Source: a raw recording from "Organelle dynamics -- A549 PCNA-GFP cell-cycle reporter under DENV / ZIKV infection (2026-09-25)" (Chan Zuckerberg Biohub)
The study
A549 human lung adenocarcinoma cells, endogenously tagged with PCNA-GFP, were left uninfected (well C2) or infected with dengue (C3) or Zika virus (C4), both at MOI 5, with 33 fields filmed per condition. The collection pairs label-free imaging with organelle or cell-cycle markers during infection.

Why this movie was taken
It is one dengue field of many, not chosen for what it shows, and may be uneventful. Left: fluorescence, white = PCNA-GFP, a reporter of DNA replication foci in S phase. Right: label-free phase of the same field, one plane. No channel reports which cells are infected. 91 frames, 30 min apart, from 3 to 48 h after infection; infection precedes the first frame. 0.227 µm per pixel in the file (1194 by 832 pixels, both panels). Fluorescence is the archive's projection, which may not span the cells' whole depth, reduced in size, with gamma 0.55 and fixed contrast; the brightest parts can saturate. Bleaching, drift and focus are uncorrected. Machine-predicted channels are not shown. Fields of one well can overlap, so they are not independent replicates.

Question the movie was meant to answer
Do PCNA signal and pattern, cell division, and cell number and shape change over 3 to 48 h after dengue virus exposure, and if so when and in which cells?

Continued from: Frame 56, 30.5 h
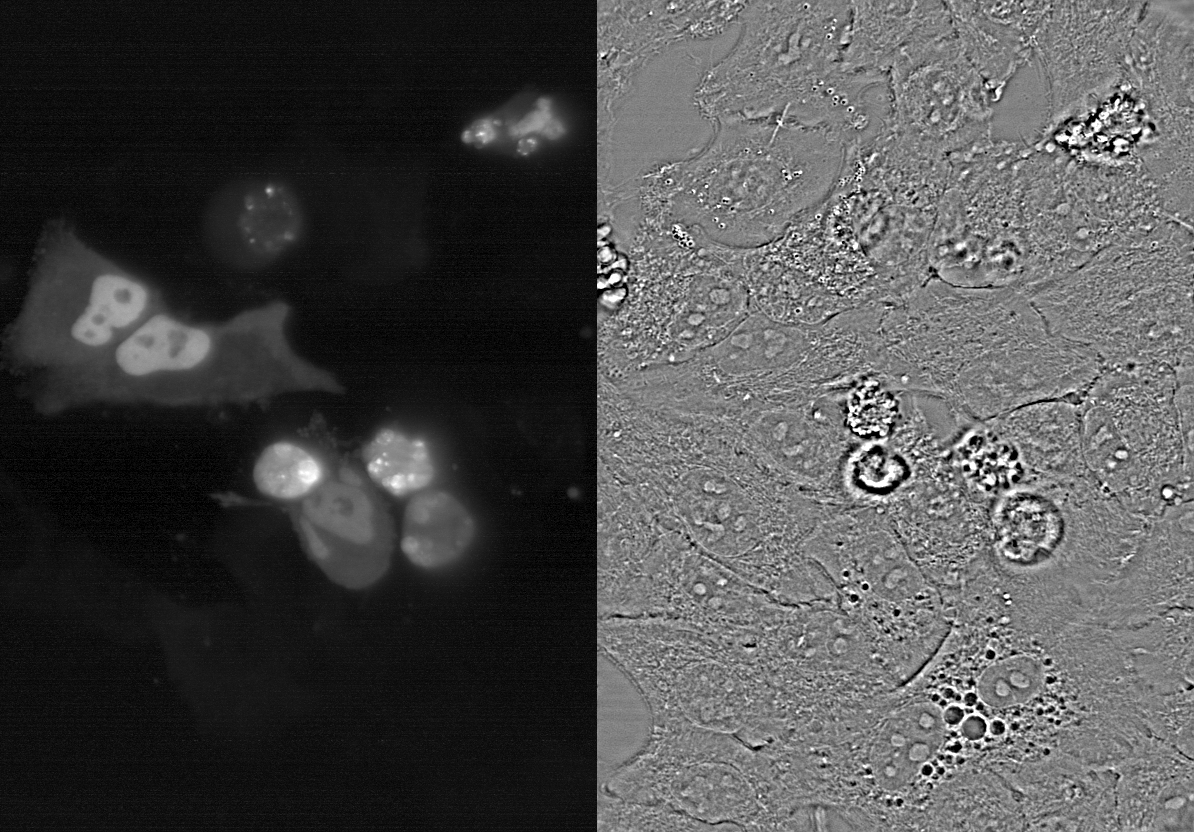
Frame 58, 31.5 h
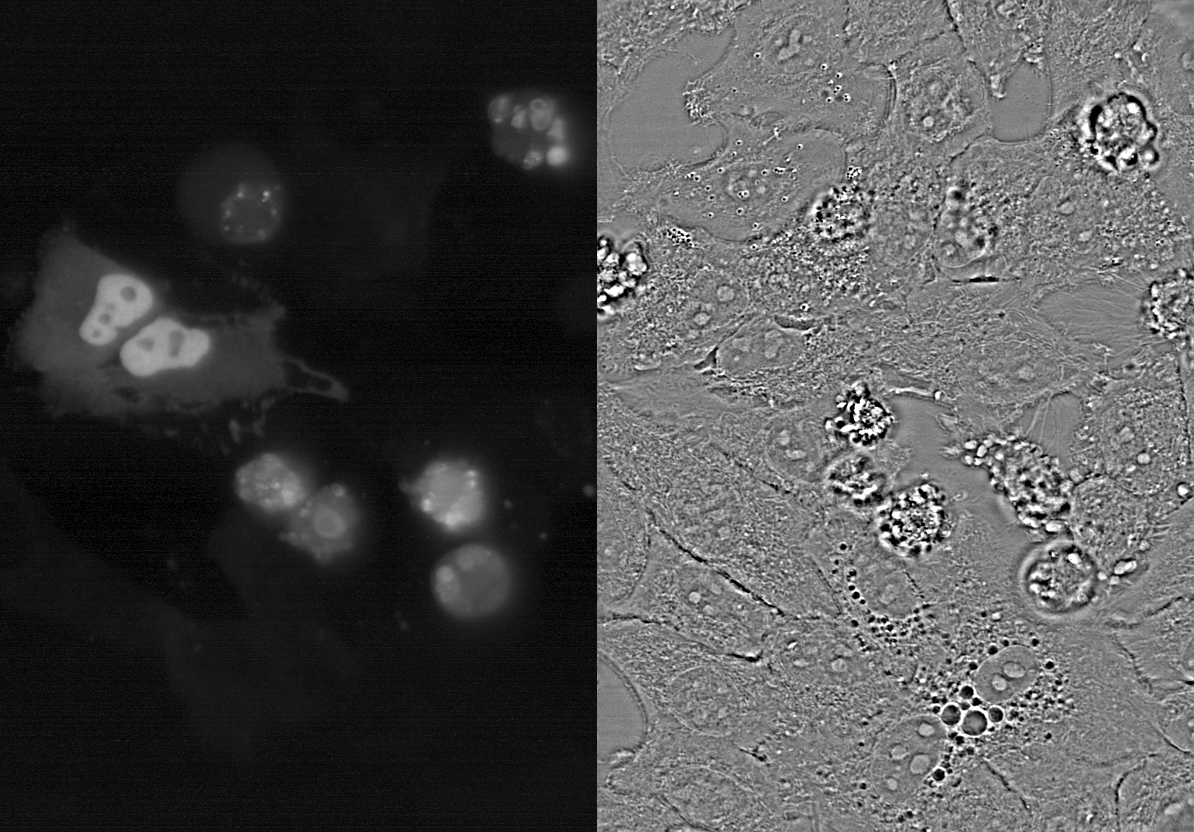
The lobed-nucleus daughter dies abruptly. It is still spread at 30.5 h, but by 31.0 h it has contracted into a cluster of blebs with no distinct nucleus, and by 31.5 h it is a smaller blebbed mass around a ring-like body. This fits apoptosis about 14.5 h after division, so both daughters of the lower-right cell are now dead. Missegregation could have contributed here, but its sister died without visible nuclear bodies.

Two unlabelled cells draw in at 31.0 h as the sheet opens. One, at the right edge, leaves fibres across bare substrate and is rough and blebbed at 31.5 h, which fits either the end of mitosis or early death. The other rounds smoothly beside two corpses and is spread, granular cytoplasm by 31.5 h, favouring division. A corpse beside it dims at 31.0 h and then brightens again, probably because the rounding cell lifted it out of focus. The upper-right cell's PCNA is now packaged into rounded bodies, continuing its apoptotic breakdown.

Only the upper-left daughters remain intact among the brightly labelled cells. Their nuclei stay smooth 16 h after division, but one margin thins into retracting strands, which could reflect movement or early detachment.

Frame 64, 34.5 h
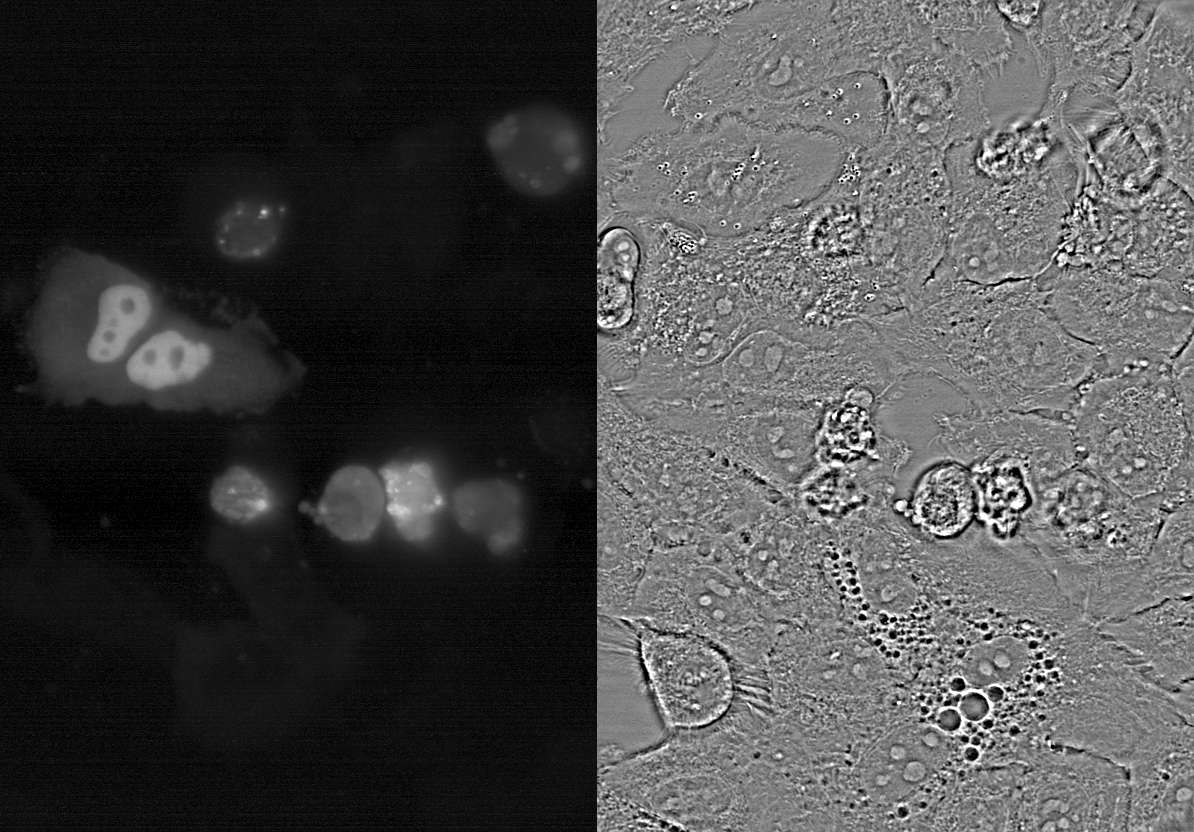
The corpses now move through a shared late-death sequence, and no brightly labelled cell newly dies. The lobed daughter's blebs swell and fuse by 33.0 h into a smooth sphere with a small residual cluster. Its sister, dead since 26.0 h, loses its refractile edge by 33.0 h and dims, and the upper-right cell balloons before fading by 34.5 h. The first cell's balloon has also faded. This fits secondary necrosis: uncleared apoptotic cells take up water, then their membranes leak.

The upper-left daughters pull in their strands but stay spread, favouring movement over detachment. Their nuclei remain focus-free 19 h after division, strengthening a G1 delay or arrest. No boundary is visible between them, but they were clearly two cells just after division, so overlap is likelier than fusion.

Unlabelled cells still appear to divide. The blebbed cell at the right edge is flat cytoplasm again by 32.0-32.5 h, favouring mitosis over death. Another contracts onto retraction fibres at 32.0 h and has respread by 32.5 h. A smooth cell contracts the same way at the lower left by 34.5 h, perhaps entering mitosis.

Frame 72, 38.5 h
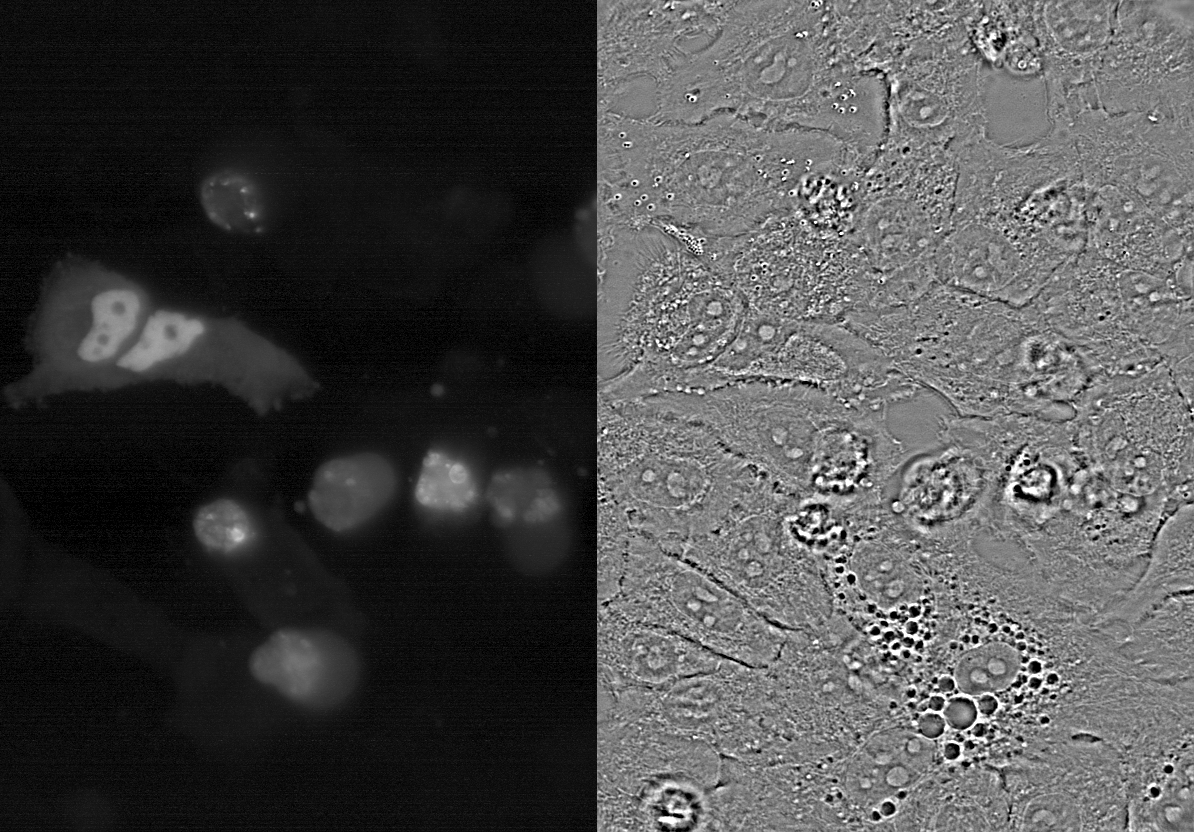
Dead cells keep leaking while the surviving sheet spreads over vacated substrate. The lobed daughter's corpse stays a sharply bounded sphere through 36.5 h, loses its refractile edge by 37.0-38.0 h and then bulges, fitting delayed membrane failure. The upper-right corpse extrudes a dim balloon by 36.0-36.5 h and shifts toward the edge of view. A PCNA-bright body with a similar balloon appears at 38.5 h without earlier rounding there, so it is probably a drifting corpse, not a new death.

An unlabelled cell beside the upper-right corpse becomes a blebbed mass by 35.0 h, probably dying. The cell that contracted at the lower left has respread by 35.0-35.5 h with two compact nuclei in its place, so it probably divided. Another, at the lower edge, is round at 36.0 h and spreading by 36.5-37.0 h; the rough refractile body seen from 37.0 h lies over spread cytoplasm and may be a drifted corpse.

The upper-left pair remains focus-free 23 h after division, strengthening prolonged G1 or cell-cycle exit. A surviving cell's vesicles take up more of its cytoplasm; dark where dense nucleoli are bright, they may be fluid vacuoles, with no established dengue link, since uninfected cells carry smaller clusters.

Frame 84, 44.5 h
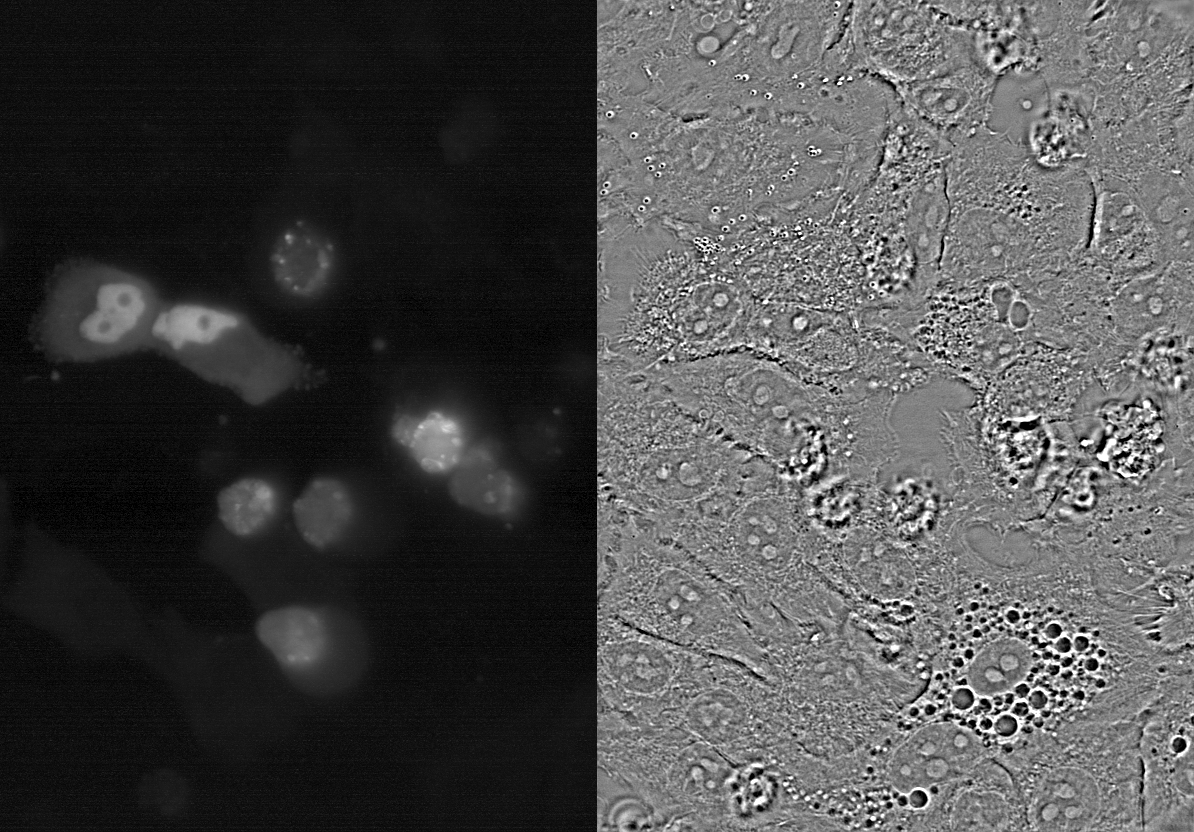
The upper-left daughters separate into two distinct cells after hours of apparently continuous cytoplasm. A gap opens between their nuclei from about 41.5 h, and by 44.5 h their bodies meet only at a narrow junction, so they had probably overlapped. Both nuclei remain focus-free 29 h after division, strengthening prolonged G1 or cell-cycle exit.

A cell without detectable PCNA-GFP near the central gap divides. It rounds smoothly by 40.5 h, leaving a fan of retraction fibres, becomes an angular body with blebs at its ends at 41.0 h, as in late mitosis, and by 41.5 h is two granular, spreading masses with a cleft between them. Division therefore continues past 40 h. Another unlabelled cell, at the right edge, blebs heavily from 42.5 h and contracts by 44.5 h, probably dying.

The lobed daughter's corpse swells a balloon that dims to almost nothing, leaving a compact core, consistent with membrane leakage. The vacuolated survivor's vesicles increasingly ring its intact nucleus, so this is not yet death; infection stress or fluid handling could contribute.

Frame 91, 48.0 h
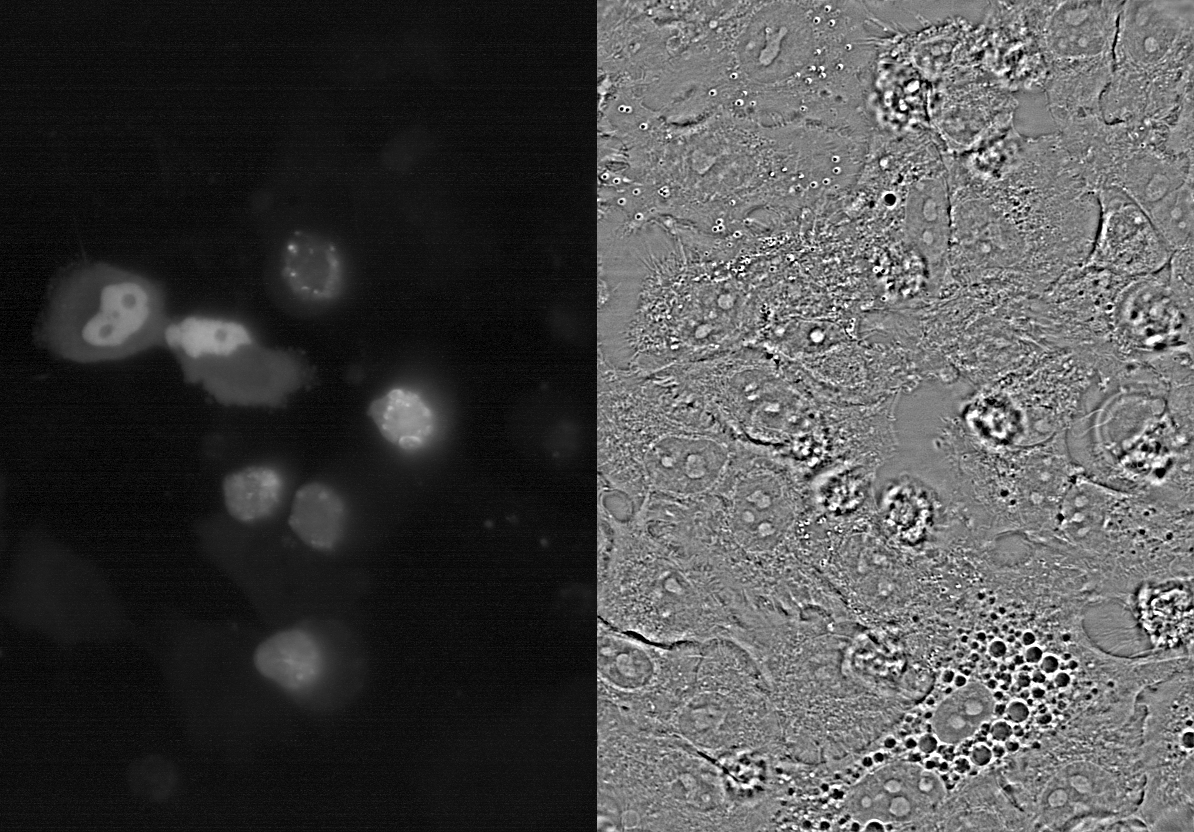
An unlabelled cell at the right edge completes its death as the only two intact brightly labelled cells stay out of S phase. Already blebbing and contracted, it rounds into a refractile body by 45.0-45.5 h, then swells; by 48.0 h a smooth, faint balloon surrounds granular remains. This fits secondary necrosis, reached hours sooner than in the first labelled corpse. Rough, blebbed masses also appear at the upper and lower-right margins, either new deaths or drifted corpses. Corpses are rare in three uninfected fields, where one labelled cell dies, so excess death in the dengue well is plausible, though the fields are few.

A dim PCNA-containing corpse moves off between 45.5 and 46.0 h and is gone by 47.0 h, so that loss of signal is detachment, not leakage. Specks in the remaining corpses are probably condensed debris, not replication foci.

The upper-left daughters end focus-free 32.5 h after division, consistent with prolonged G1 or cell-cycle exit; one shortens its trailing cytoplasm but stays attached. Three uninfected daughters also stay focus-free for about 30 to 34 h, so this arrest needs no virus; lung cancer cells with intact p53 can enter p21-dependent quiescence on their own (PMC11876327). The heavily vacuolated cell keeps an intact, nucleolated nucleus.

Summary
PCNA clamps polymerase to DNA, so its foci mark replication. This dengue-exposed A549 sheet first kept cycling, then its labelled cells mostly died or stayed out of S phase. One cell finished S phase by 4.0-4.5 h and divided by 6.0 h; two neighbours left S phase at 12.5-14 h and divided by 15.5 and 17.0 h. All three had short apparent G2 phases (about 1-3 h; 1.5-5 h in six uninfected cells), followed by envelope breakdown, PCNA release and re-import into daughter nuclei. The first daughters gained foci about 5 h after division, as uninfected daughters did.

Four other replicating cells lost their foci partway through S phase, and all four died. In all, six labelled cells died with retraction, blebbing and usually nuclear fragmentation, consistent with apoptosis: at about 14, 21, 23, 26, 30 and 31 h. They included replicating and focus-free cells. Uncleared corpses later ballooned and dimmed, fitting secondary necrosis. Unlabelled cells divided to at least 41 h and also died, while survivors spread over vacated substrate. Only the upper-left daughters remained intact among the brightly labelled cells, focus-free to 48 h.

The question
Partly. PCNA pattern changes cell by cell: S-phase foci from 3 h, labelled divisions at 5.5-6.0, 14.5-15.5 and 16.0-17.0 h, then no sustained replication in intact, brightly labelled cells after about 25 h. Unlabelled cells still divided at 26.5, 29 and 41 h, so division did not stop. Labelled cells changed shape and died at 14.0-31.5 h; unlabelled deaths began by 22.5 h and continued late. Brightly labelled intact cells fell to two, but total number was not counted, and migration and drift confound it. In three uninfected fields, labelled cells multiplied, corpses were rare and one labelled death was seen (about 44 h). Excess death and interrupted S phase are therefore the changes most likely linked to exposure; brief G2, prolonged G1 and vesicles also occur without virus. Infection status is unknown and the fields are few, so the movie cannot attribute any single death to dengue.

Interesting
1. Four cells lost S-phase foci within about 1-2.5 h, without large late clumps, then partly regained them or died. Uninfected nuclei soften slowly in early S but keep foci through a 13-15 h S phase. Replication stress, whether inherited or from infection, is plausible; I am confident of the focus loss, moderately of the difference. Testing: EdU pulses, γH2AX, RPA and caspase reporters with viral staining, across many lineages in both wells.

2. First-pair daughters gained foci about 5 h after division, but the upper-left pair had none for 32.5 h. Three uninfected daughters did the same for 30-34 h, so spontaneous quiescence, known in lung cancer cells with intact p53 (PMC11876327), explains it without virus. Testing: p21 and CDK2-activity reporters, comparing the frequency of long G1 between wells at matched density.

3. A surviving cell accumulated large vesicles around an intact nucleus, few at 15.5 h, clustered by 21 h and about five times as many by 48 h. Uninfected cells hold similar but smaller clusters, so exposure might enlarge rather than create them; identity (swollen ER, endolysosomes or lipid droplets) is uncertain. Testing: ER, LAMP1 and neutral-lipid markers alongside dengue NS3 or dsRNA staining, and vesicle load per cell in both wells.

